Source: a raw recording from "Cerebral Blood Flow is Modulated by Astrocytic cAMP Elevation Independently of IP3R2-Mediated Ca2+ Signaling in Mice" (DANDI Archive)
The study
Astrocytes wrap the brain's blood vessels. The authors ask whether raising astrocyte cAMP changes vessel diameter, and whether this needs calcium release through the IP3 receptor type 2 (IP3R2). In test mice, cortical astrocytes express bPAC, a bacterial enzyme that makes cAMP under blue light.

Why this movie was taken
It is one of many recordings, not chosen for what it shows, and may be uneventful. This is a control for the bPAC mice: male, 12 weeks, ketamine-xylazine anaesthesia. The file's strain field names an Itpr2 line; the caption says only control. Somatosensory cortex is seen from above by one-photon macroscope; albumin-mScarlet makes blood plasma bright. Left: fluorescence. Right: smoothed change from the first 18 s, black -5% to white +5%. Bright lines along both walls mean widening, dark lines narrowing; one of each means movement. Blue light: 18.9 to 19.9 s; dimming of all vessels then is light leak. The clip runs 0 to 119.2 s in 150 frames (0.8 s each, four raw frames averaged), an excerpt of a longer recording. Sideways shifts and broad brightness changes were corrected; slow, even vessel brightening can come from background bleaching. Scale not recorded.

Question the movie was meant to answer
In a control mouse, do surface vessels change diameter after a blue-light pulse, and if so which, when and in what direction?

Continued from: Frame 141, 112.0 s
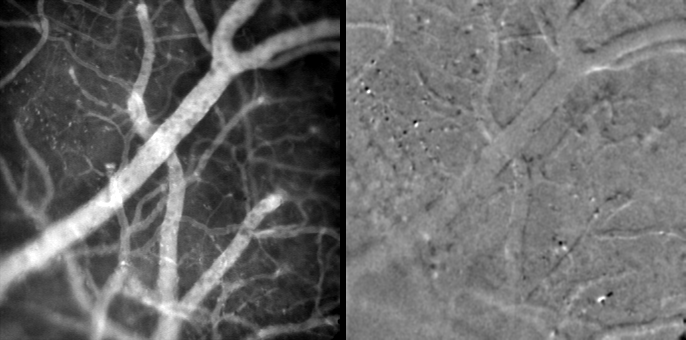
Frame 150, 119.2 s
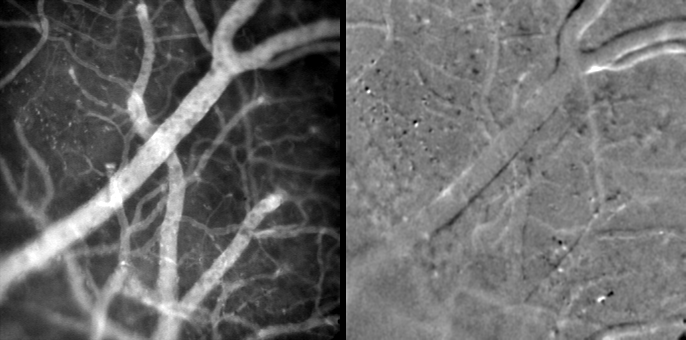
The venous trunk ends the clip still rocking, with no sustained width change 100 s after the pulse: from 112.8 s it averages only 0.3 to 0.6% below baseline. The whole field no longer jumps but stays where the alignment put it at 112.0 s, so the trunk's edges are weaker overall. Its opposite-signed walls are stronger at 114.4 and 119.2 s, on the every-second-sample beat. The weak phases, nearly blank at 112.0 and 113.6 s, keep a dark lower wall at 116.8 and 118.4 s. The upper wall never darkens to match, so incomplete recoil, probably from breathing of varying depth, explains this better than narrowing.

Several small vessels brighten almost together at the end: a fine vertical vessel below the fork from 118.4 s, then much of the thin winding vessel at 119.2 s. Both fill across the lumen even when movement is allowed for, so plasma-rich blood is likelier than tissue moving through focus, and slight dilation is possible. Both also brightened before the pulse, the fine vessel at 17.6 s, and the clip ends before persistence can be judged. Overall, this control shows spontaneous fluctuation and passive movement, with no convincing light-evoked diameter change.

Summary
Pial arterioles set their calibre by smooth muscle tone, which astrocyte endfeet can influence, while veins follow more passively. Albumin-mScarlet marks the plasma, so the lumen edges show width. A thin winding vessel of unproven type switched between bright and dark states: mostly bright to 11.2 s, dark from 12.0 to 44.0 s, bright at 45.6 s, then near or slightly below baseline until a rise at 119.2 s. A capillary beyond the trunk brightened between 5.6 and 7.2 s, peaked near 58 s and faded. Both changed without measurable widening, so varying plasma share is the better explanation.

The large trunk, probably a vein, drifted and rocked with the cortex. Local rocking alternated between samples at about 26 to 44, 61 to 72 and 78 s onward, with opposite directions at the fork and lower trunk. From 94.4 s the whole field also jumped between two positions, an alignment effect that exaggerates the trunk's swings.

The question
I saw no convincing diameter change after the pulse. For the large veins this is fairly clear: averaged over each period, most widths stayed within about 1% of baseline. In a bPAC mouse filmed and measured the same way, a vein widened by about 5%, peaking some 16 s after its pulse began. The nearly blank trunk walls at 108.8 s agree.

Veins are the less sensitive test. Blue light alone dilated surface arterioles but not veins in mice without light-sensitive proteins (PMC5290324), and no vessel here is securely an arteriole. For small vessels the movie therefore answers only partly. The winding vessel's darkening preceded the light, and its 45.6 s brightening brought no widening and faded by about 52 s. One animal and one pulse cannot establish absence of a light effect.

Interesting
1. Small vessels switch plasma signal within about a second, individually, without widening and without light. I am fairly confident this is varying blood cell content. Labelled red cells with line scans of width would test it.

2. The local rocking changes phase between episodes, as expected of breathing aliased by the sampling, and four other recordings, one from this subject, lack it. Confidence in breathing is moderate. Strong samples are also 0.2 to 0.7% narrower along the trunk, perhaps venous narrowing with each beat or unequal sharpness. Faster unaligned imaging with respiration recorded would decide.

3. The dark spots in the veins stay fixed throughout, so they are not flowing clumps of blood cells. Adherent leukocytes or structures in the wall are possible. A leukocyte label would distinguish them.

